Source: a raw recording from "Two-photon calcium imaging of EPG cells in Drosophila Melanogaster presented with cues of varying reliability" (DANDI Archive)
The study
The authors image EPG head-direction neurons in head-fixed Drosophila walking on an air-supported ball, with a visual stripe and/or wind as direction cues, to ask how cue reliability shapes the head-direction signal and how cues are combined and learned.

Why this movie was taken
One of many recordings, not chosen for its content. Wind is the only direction cue, in closed loop (moves with the fly's turns), before a block pairing stripe and wind. Adult female, 60D05/GCaMP7f; GCaMP7f brightens with calcium. Two-photon imaging of the protocerebral bridge, which runs across the frame; each half maps the full circle of directions. Top: fluorescence, mean of 12 planes. Bottom: rise above each pixel's 20th percentile in the clip, more smoothed; leftover brain movement also shows. Each frame averages 3 volumes, about 0.33 s apart, 0-59.48 s; in-plane motion corrected, rotated 90 degrees, possibly mirrored, fixed contrast, scale not recorded. Cumulative heading on the ball (sampled every 1.5 s): between 0 and 79 degrees until 21 s, steady near 61 until 42 s, 51 at 43.5 s, -26 at 45 s, -130 at 46.5 s, -181 at 48 s, -273 at 49.5 s, then -265 to -285.

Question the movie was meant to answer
Where along the bridge is EPG activity, and how do its position and strength relate to the fly's heading when wind is the only cue?

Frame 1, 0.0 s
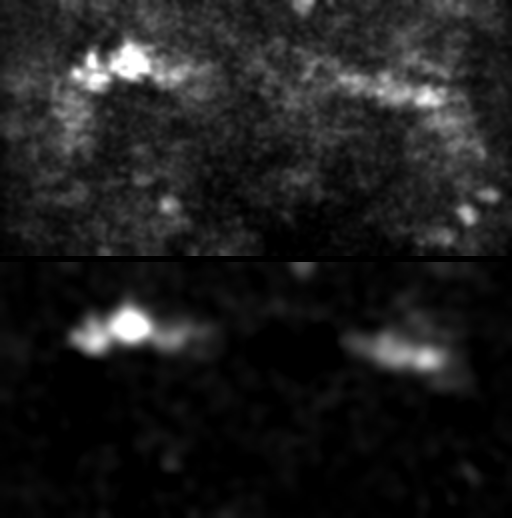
The EPG neurons form the fly's compass. Each takes input in one wedge of the ellipsoid body and sends an axon to one glomerulus of the protocerebral bridge, where GCaMP7f reports its calcium here. In other work, local excitation through partner neurons and broad inhibition keep a single bump of activity on the ring. Turning signals shift it, and ring neurons carrying visual or wind cues anchor it. Because each half of the bridge repeats the full circle, one bump should appear twice, about half a bridge apart, and both copies should move the same way along it. With wind alone in closed loop, this movie tests whether the bump holds while heading is stable and travels when the fly turns.

The compass is already active. One group of EPG axons is strongly active in the left-hand half as displayed, peaking lateral to its middle with weaker flanks in neighbouring glomeruli. A second, weaker group occupies the other half, strongest toward its lateral part, while the medial bridge and both descending lateral ends are quiet. The spacing fits two copies of one heading estimate. The inequality between halves may reflect labelling or depth rather than direction. One frame cannot reveal how this position maps onto heading, since each fly's offset is arbitrary.

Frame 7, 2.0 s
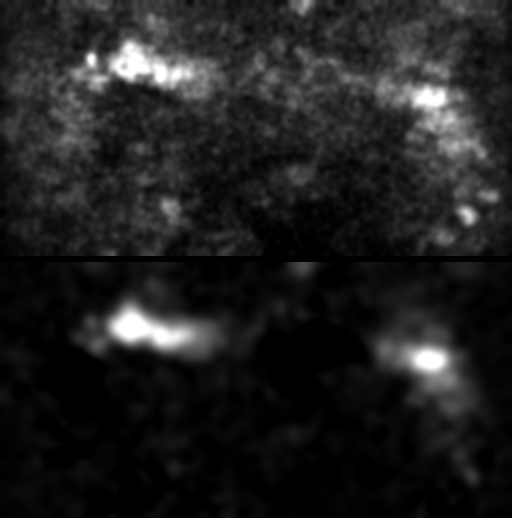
The compass bump is sliding along the bridge, and both copies move the same way. In the left-hand half, EPG axons in the lateral flank lose calcium while those just medial to the peak gain it, with the peak glomerulus active throughout. In the other half, activity drains from the medial part and builds in the lateral glomeruli, reaching the top of the descending end. Left is medial on one side and lateral on the other, so this shared rightward shift is what two copies of one ring should do, supporting the single-estimate reading.

The handover is gradual over about 2 s and amounts to about one glomerulus, roughly 45 degrees on the ring. Activity passes between neighbours rather than jumping, as expected if the bump is pushed round the ring; slow calcium decay would smear it somewhat. The recorded turning does not account for it: heading differs by only 9 degrees between 0 and 1.5 s, when most of the shift was done. The bump may be drifting under a weak wind anchor, or the fly may have made a quick turn and return between readings. The right-hand copy also strengthens, so the early inequality between halves was not purely fixed by labelling or depth.

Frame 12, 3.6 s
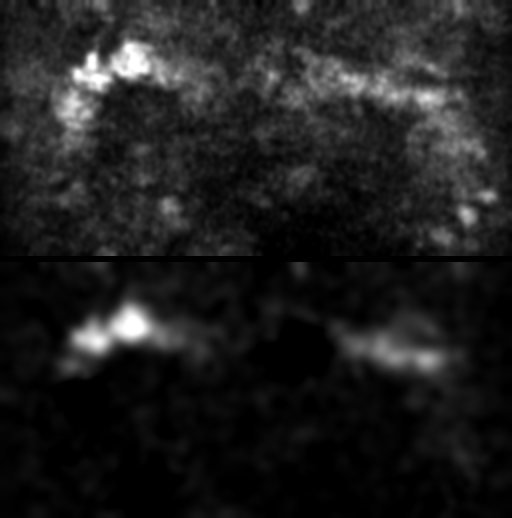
The compass bump has reversed and is now sliding back the other way, again in step in both halves. In the left-hand half, EPG axons medial to the peak lose calcium while lateral neighbours gain it, and by 3.6 s activity reaches the top of the descending end. In the right-hand half, the lateral descending glomeruli go quiet and more medial ones fill in. The peak glomerulus on the left stays active throughout, and the shift is about one and a half glomeruli, near 70 degrees on the ring.

The bump moves mainly in two steps, one by about 2.6 s and one in the last third of a second. Heading rises from 9 to 39 degrees between 1.5 and 3.0 s, so a turn may drive part of this shift. However, heading was already rising slightly during the opposite slide before it, so the two slides cannot both follow the readings, and the bump moves about twice as far as the fly turns. Drift under a weak wind anchor, or correction of an earlier drift, is therefore likely to contribute. The right-hand copy also becomes broader and dimmer, perhaps because activity is now split between neighbouring glomeruli. Lingering calcium in the axons being left behind could add to that breadth.

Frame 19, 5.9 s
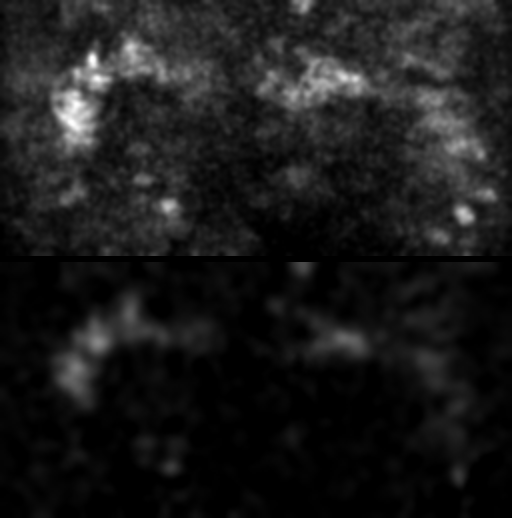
The compass bump pauses for about a second, then moves on in the direction it had already taken, again in step in both halves. Until 4.6 s, the same EPG axons dominate, with only a brief gain medial to the left-hand peak. From 4.9 s, and mostly between 5.2 and 5.9 s, that peak glomerulus loses calcium as activity passes through its lateral neighbour into the top of the descending end. In the other half, the lateral glomeruli fade while medial ones fill in.

The shift after 4.6 s is about 70 degrees on the ring, but heading rises only 15, from 43 at 4.5 s to 58 at 6.0 s. A small turn in this direction may start the movement, yet most of it changes the compass's offset from heading, as when the bump drifts or is pulled into line by a cue such as the wind. The bump may weaken somewhat as it moves, but the near-collapse in the rise signal overstates this: raw fluorescence stays strong in the newly active glomeruli, whose 20th-percentile baseline is probably high.

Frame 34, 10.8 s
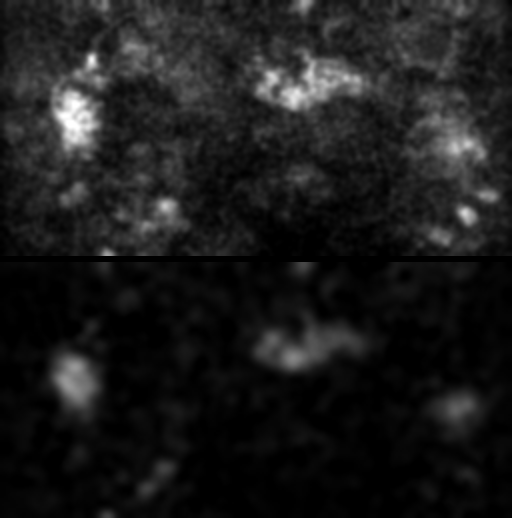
The compass bump stays roughly put for about 3 s, then finishes moving the way it was already going and sharpens. Until about 8.5 s, EPG axons at the top of the left-hand descending end share activity with their medial neighbours, and the bump's rise signal weakens. From 9.2 s the neighbours lose calcium while the descending axons strengthen. In the other half, activity spreads into the most medial glomeruli.

By 10.8 s a third patch has grown at that half's lateral descending end. This does not require a second heading: each half is a circle cut open, so a bump straddling the cut would appear at both its medial and lateral ends.

Narrowing on the left probably reflects inhibition silencing the flanks as one direction wins, with lingering calcium decaying. The last outward move, about half a glomerulus, accompanies a rise in heading from 42 degrees at 9.0 s to 60 at 10.5 s, so a turn probably drives it. The longer journey is different. Since about 3.3 s the bump has moved some 130-145 degrees, about three glomeruli, while heading rose only about 20. Most of that happened before 6 s, so the compass shifted its offset then, through drift or re-anchoring, and has since followed the fly.

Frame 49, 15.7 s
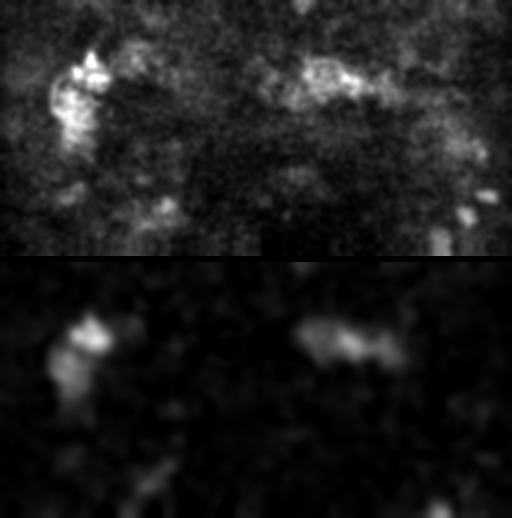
The compass bump edges a little further the way it was going, reaching its extreme near 12 s, then reverses and travels back, again in step in both halves. At the extreme, the most medial EPG axons of the right-hand half and that half's lateral descending glomerulus are strongest together. As the bump returns, the lateral patch fades, nearly gone by 13.4 s, then the medial axons lose calcium while more lateral neighbours gain it. This supports the earlier reading: the third patch was the same bump straddling the cut in the circle.

On the left, the descending axons hold until about 14 s, then their medial neighbour lights up and dominates by 15.7 s, while the descending ones stay partly active, perhaps through lingering calcium. The return comes in two steps, one by about 13.4 s and one after 14.4 s, and totals one to one and a half glomeruli. The fly's turning explains it: heading rises from 60 to 79 degrees by 12.0 s, then falls to 61 at 13.5 s and 43 at 15.0 s. The bump reverses with the fly, although it moves somewhat further than heading does.

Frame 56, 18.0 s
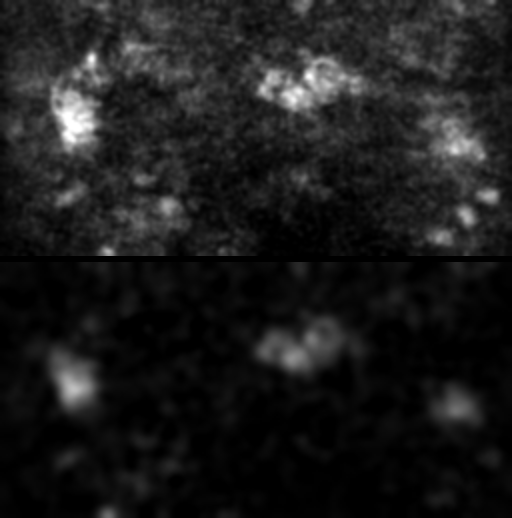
The compass bump creeps a little further on its return, then reverses abruptly and swings back to near its earlier extreme, in step in both halves. Until 17.0 s, the left-hand EPG axons just medial to the descending end dominate, with their next medial neighbour joining weakly from 16.3 s. Between 17.3 and 18.0 s, these axons lose most of their calcium and the descending axons take over. In the other half, the most medial axons brighten while those lateral to them fade, and the lateral descending patch reappears, again as expected for a bump straddling the cut.

The shift is about one glomerulus or slightly more in roughly a second, faster than the earlier slide this way. A turn drives it: heading is steady near 41-43 degrees from 15.0 to 16.5 s, then jumps to 75 by 18.0 s. The rapid fall also shows that calcium clears in under a second, so the descending axons' activity at 15.7 s was probably true bump width, not lingering calcium as I suggested.

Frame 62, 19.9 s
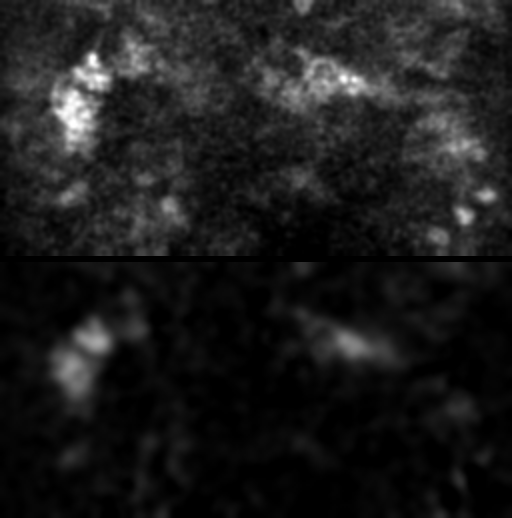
The compass bump turns round again and travels back off its extreme, in step in both halves. The right-hand half's lateral descending patch goes first, mostly faded by 18.6 s, as expected if it is the bump's trailing edge across the cut. The most medial EPG axons there then lose calcium, while those just lateral to them gain it and dominate by 19.6 s. In the left-hand half, the descending axons dim slowly as their medial neighbour rises to match them, and the next medial one is faintly active by 19.9 s.

The shift is about one glomerulus over nearly 2 s, slower than the swing out. Heading falls from 75 degrees at 18.0 s to 39 at 19.5 s, so bump and fly reverse together once more. The bump has now gone back and forth over the same few glomeruli in time with small turns, each time returning to the same place for the same heading. A compass with a steady offset behaves this way; a drifting one would not.

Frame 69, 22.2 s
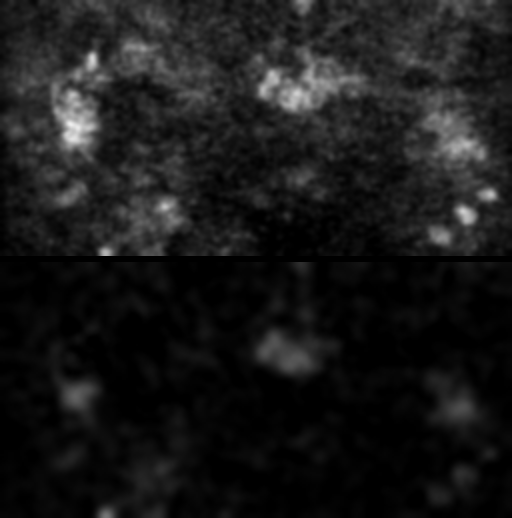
The compass bump swings back toward its extreme within about a third of a second, then nearly settles as heading becomes steady. At 20.3 s the left-hand EPG axons just medial to the descending end have lost most of their calcium, the descending glomerulus dominates, and the right-hand half's medial axons fill in as its lateral descending patch returns. This roughly one-glomerulus step, matched in both halves, again fits a quick turn better than slow drift.

The bump mostly holds until 21.6 s, then edges outward: the most medial right-hand axons come to dominate, while left-hand activity shrinks into the lower part of the descending glomerulus. Heading is near 61 degrees from 21 s, so this small late creep may be drift or a turn missed by the 1.5 s sampling.

The bump also weakens from 21.9 s, modestly in raw fluorescence and more in the rise signal. In other work EPG activity falls when flies turn less, so the fly may have stopped walking, but walking speed is not given.

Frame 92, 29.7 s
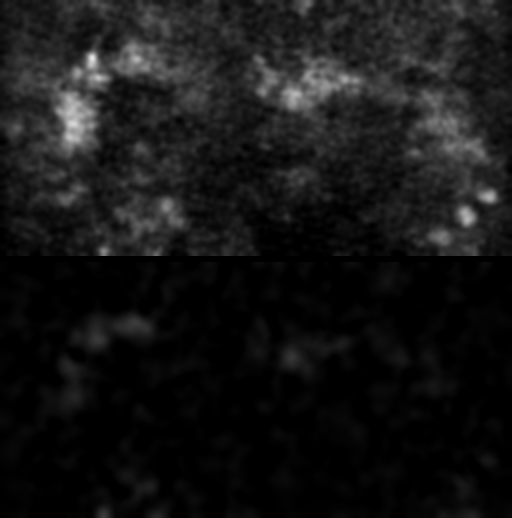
The compass goes quiet while heading holds near 61 degrees. The bump is still clear at 23.5 s, then its rise signal falls by 24.8 s and almost vanishes by 26.1-27.1 s in both halves. It fades largely in place rather than travelling, as expected if turning signals have stopped.

Raw fluorescence falls less: the left-hand descending glomerulus and the right-hand medial axons remain brightest. A weak bump may therefore persist, with the percentile baseline subtracting it if this state lasts, although uneven labelling or resting fluorescence could contribute. A near-zero rise signal does not show that the heading memory is lost. Reduced drive as the fly stands still is the likely cause, but walking is not reported.

By 29.7 s, the left-hand axons at and medial to the top of the descending end gain calcium faintly, while the right-hand lateral patch is dimmer. This may be slight drift back from the extreme, but it is too weak to establish a new bump position.

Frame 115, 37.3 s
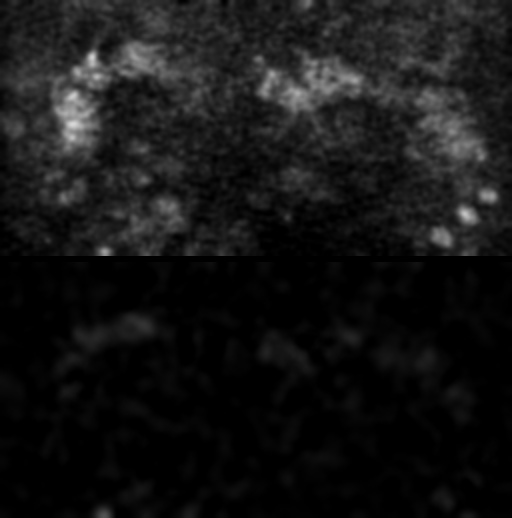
The compass stays in its quiet state while heading holds near 61 degrees. No strong bump forms, yet raw fluorescence keeps the same uneven pattern, brightest in the left-hand descending end and the right-hand medial axons. The quiet has lasted about 12 s, a fifth of the clip, so it could largely set the 20th-percentile baseline for these axons. That strengthens the idea that a weak standing bump is being subtracted, although resting fluorescence or uneven labelling could look the same.

The changes are small. Around 30.1-30.7 s the left-hand descending axons briefly gain a little calcium. From 34.0 s, left-hand EPG axons at and medial to the top of the descending end gain more, stay raised until about 36.6 s, and have only partly fallen back by 37.3 s. The right half shows a fainter rise lateral to its medial axons, in the place the second copy should occupy. Both lie in the direction of the earlier return, so the weak bump may wander slightly, by less than half a glomerulus, without a reported turn, probably because drive and wind anchoring are weak. Residual brain movement could contribute.

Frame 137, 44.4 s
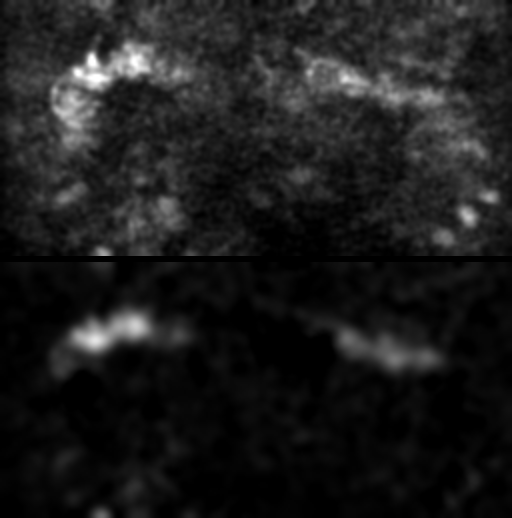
The compass regains strength in place, then the bump moves as a large turn begins. From 40.9 s, while heading is still near 61 degrees, calcium rises in the left-hand descending axons, their medial neighbour and the right-hand medial axons. By 43.1 s the right-hand lateral patch has returned too. Renewed walking or arousal probably raises the drive before the turn, though neither is reported.

By 44.4 s the left-hand copy has moved medially and the right-hand copy laterally, about one and a half glomeruli each, while heading falls from 51 toward -26 degrees. In this view, falling heading therefore moves both copies rightward, as turning signals would.

EPG axons left behind, in the lower part of the left-hand descending end and the most medial right half, become dimmer in raw fluorescence than during the quiet; the upper descending part has fallen only to about its quiet level. Part of that quiet-state signal was therefore probably calcium, not resting fluorescence or labelling. With recovery at the same position, this supports a weak standing bump that preserved the heading estimate.

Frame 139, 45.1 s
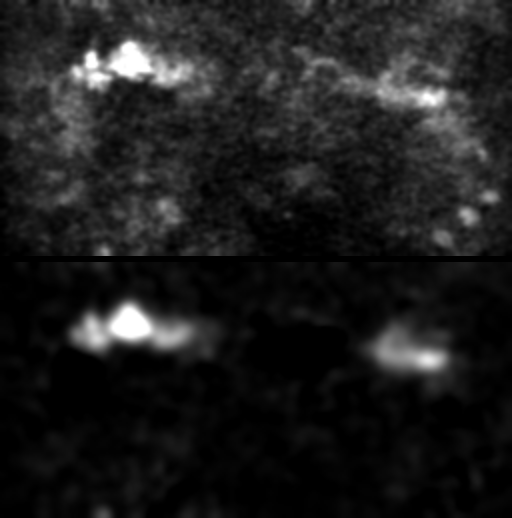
The compass bump keeps travelling rightward and gains strength as the fly turns. EPG axons in the left-hand descending end lose nearly all their remaining calcium by 44.8 s. The glomerulus two places medial to it becomes the clear peak, and its next medial neighbour lights up. In the other half, the medial axons go quiet while the more lateral glomeruli brighten, again in step. Most of this handover occurs by 44.8 s; the last third of a second adds less.

Since 43.1 s the bump has moved roughly 115-130 degrees on the ring, between two and three glomeruli, because the descending end probably holds more than one. Heading fell about 87 degrees, from near 61 to -26 at 45 s. The bump therefore follows the turn but has run ahead of it by some 20-45 degrees. In other work the EPG bump lags heading by about 0.2 s (PMC12724720), so a lead is unexpected; gain briefly above one is possible, as are errors in judging position from uneven glomeruli.

Raw fluorescence at the peaks also rises, so the strengthening is not just a low baseline. Turning probably raises the drive to EPG neurons, while inhibition clears the axons behind. Self-motion or the moving wind could each guide the shift.

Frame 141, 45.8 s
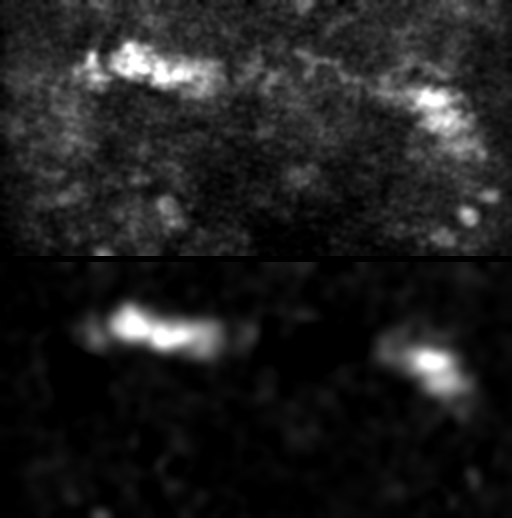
The compass bump hesitates briefly, then resumes its rightward travel as the large turn continues, in step in both halves. Until 45.4 s the same EPG axons dominate, with only a faint gain at the leading edge. By 45.8 s the left-hand lateral flank has lost most of its calcium, and the glomerulus medial to the peak has risen to match it, with activity reaching further medially. In the other half, the trailing medial axons dim while the lateral ones strengthen and recruit the top of the descending end.

The shift is roughly one glomerulus or slightly less, mostly within a third of a second. Heading falls 104 degrees between 45 and 46.5 s, or about 50 over this interval if the turn were even, so gain near one still fits. The pause and step suggest an uneven turn, which the 1.5 s heading sampling cannot resolve.

The left-hand copy broadens at its leading side, probably because recruitment outpaces clearance of calcium behind it; averaging over 0.33 s adds blur.

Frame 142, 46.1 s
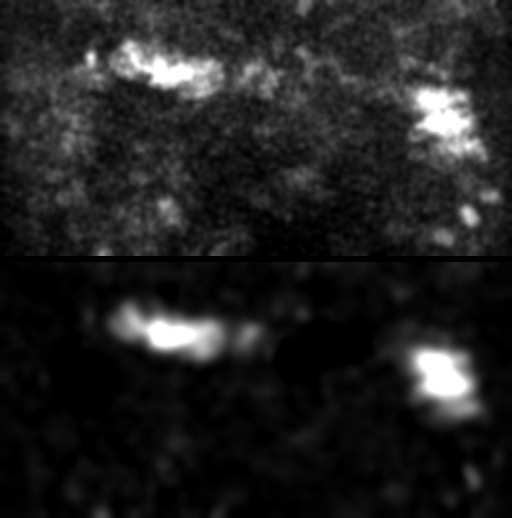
The compass bump keeps moving rightward with the turn, in step in both halves, and its right-hand copy strengthens sharply. In the left-hand half, the EPG axons that shared the peak at 45.8 s lose much of their calcium on the lateral side, so the medial partner now leads, and activity grows in glomeruli nearer the midline. In the other half, the trailing medial axons go nearly silent while those at and below the top of the descending end brighten.

The shift is roughly half a glomerulus. An even turn between the 45 and 46.5 s readings would give about 23 degrees here, so gain near one still fits.

The left-hand copy does not strengthen to match, so greater drive from turning cannot be the whole explanation. The right-hand copy also brightened when it moved laterally at 2 s, so these lateral glomeruli are probably better labelled or better sampled. A true difference between halves during turning remains possible.

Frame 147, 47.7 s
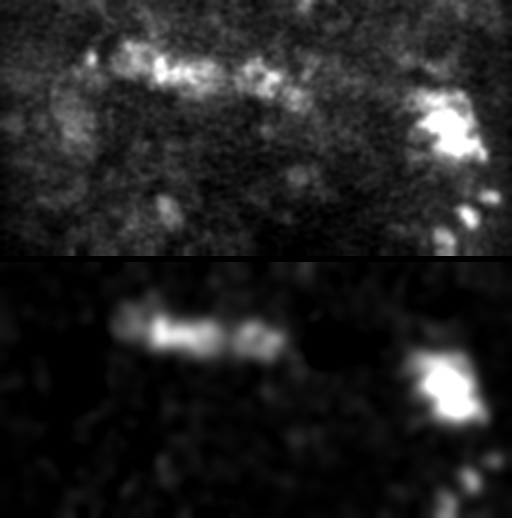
The compass bump slows but keeps moving rightward as the turn eases, in step in both halves. In the left-hand half, the lateral EPG axons and former peak steadily lose calcium, while glomeruli nearer the midline gain it and are clearly active by 47.7 s. In the other half, the descending glomerulus is recruited mostly by 46.4 s, then the peak settles lower as the top fades slightly.

The shift is about one glomerulus or less over 1.6 s. Heading falls only 51 degrees between 46.5 and 48 s, half the previous drop, so the slowing fits weaker turning signals. Interpolation gives nearly 70 degrees for this interval, so the bump may lag or its gain may dip below one, though broad activity makes its centre uncertain.

The left-hand copy spreads over several glomeruli and dims while the right-hand one stays strong, which again argues against a common change in drive. Small spots beyond the right-hand descending glomerulus also brighten, possibly EPG neurites or cell bodies joining the active group.

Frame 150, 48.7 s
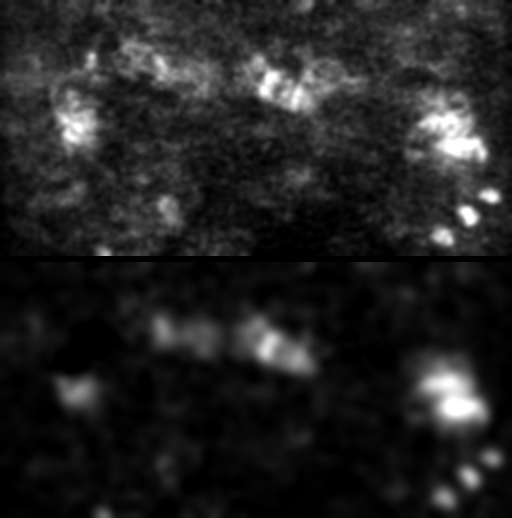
The compass bump keeps moving rightward and begins to re-enter at the opposite ends of the halves, closing the circle. In the left-hand half, lateral EPG axons keep losing calcium as activity concentrates around the midline. That half's lateral descending end lights up from 48.4 s, clearly by 48.7 s. In the other half, the upper descending axons dim while the lowest stay strong, and the most medial axons brighten well above their quiet-period level. The bump is again straddling the cut, with activity at both ends of each half.

The change is small until about 48 s, then faster. Interpolated heading is near -224 degrees, about 285 degrees from the quiet-period 61, and the bump has travelled about 265-275 degrees since 43.1 s. Reactivation of the glomeruli that held the earlier bump is therefore expected just before a full turn, supporting a ring code with overall gain near one.

A small spot below the left descending end brightens slightly as those axons activate, strengthening the guess that such spots are EPG neurites or cell bodies.

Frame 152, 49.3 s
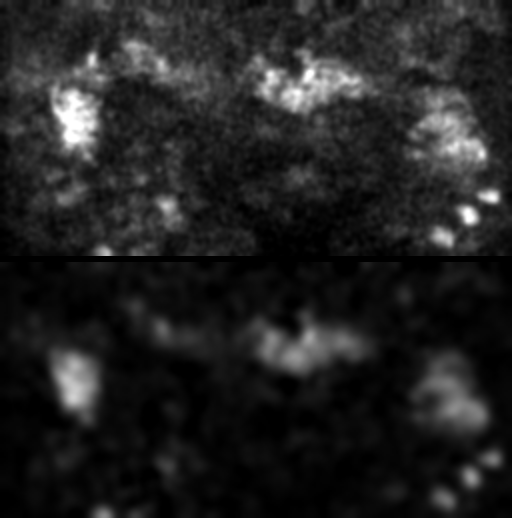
The compass bump crosses the cut in the circle and comes back to the glomeruli that held it before the turn, in step in both halves. The left-hand descending EPG axons strengthen steadily and lead by 49.3 s, while those between there and the midline fade. In the other half, the lateral descending axons lose much of their calcium, upper part first, as the medial axons gain it in two even steps, reaching further laterally. These ends trade activity as the trailing edge leaves one and the leading edge enters the other.

Interpolated heading falls about 37 degrees to near -261, roughly 320 from the quiet-period 61. Near-return to the earlier position just short of a full turn therefore further supports overall gain near one, and argues against the large lag I considered at 47.7 s.

The spots beyond the fading right-hand descending end stay bright; if they are cell bodies, calcium probably clears more slowly there.

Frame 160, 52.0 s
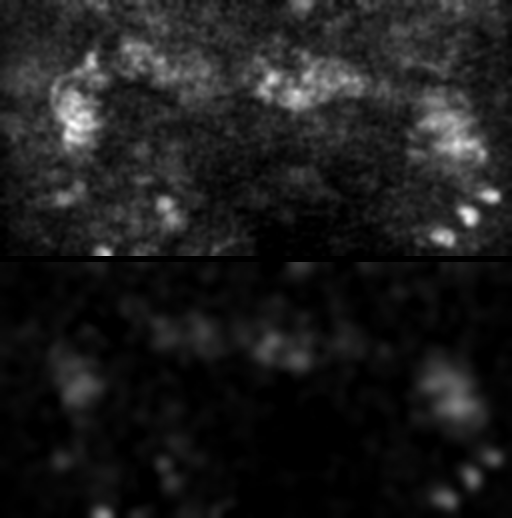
The turn is over and the compass is losing strength, with the bump fading largely in place rather than travelling on. Heading goes from -273 degrees at 49.5 s to -284 at 51.0 s and -265 at 52.5 s. EPG axons in the left-hand descending end hold until 49.7 s, then lose calcium, quickly at first. The right-hand medial axons dim over the same period, while that half's lateral descending end barely changes. As in the earlier quiet, turning drive has probably fallen, though walking is not reported.

The uneven fading includes a slight backward shift after 51 s, well under half a glomerulus, which fits the small return in heading then. The percentile baseline exaggerates the fading: in raw fluorescence the left descending end and right medial axons remain clearly active. Continued activity at the right lateral end, dim during the first quiet, fits a heading 14-34 degrees short of a full turn, less than one glomerulus.

The spots beyond that end stay bright alongside its active axons, so slow calcium clearance, as I suggested at 49.3 s, is not needed to explain them.

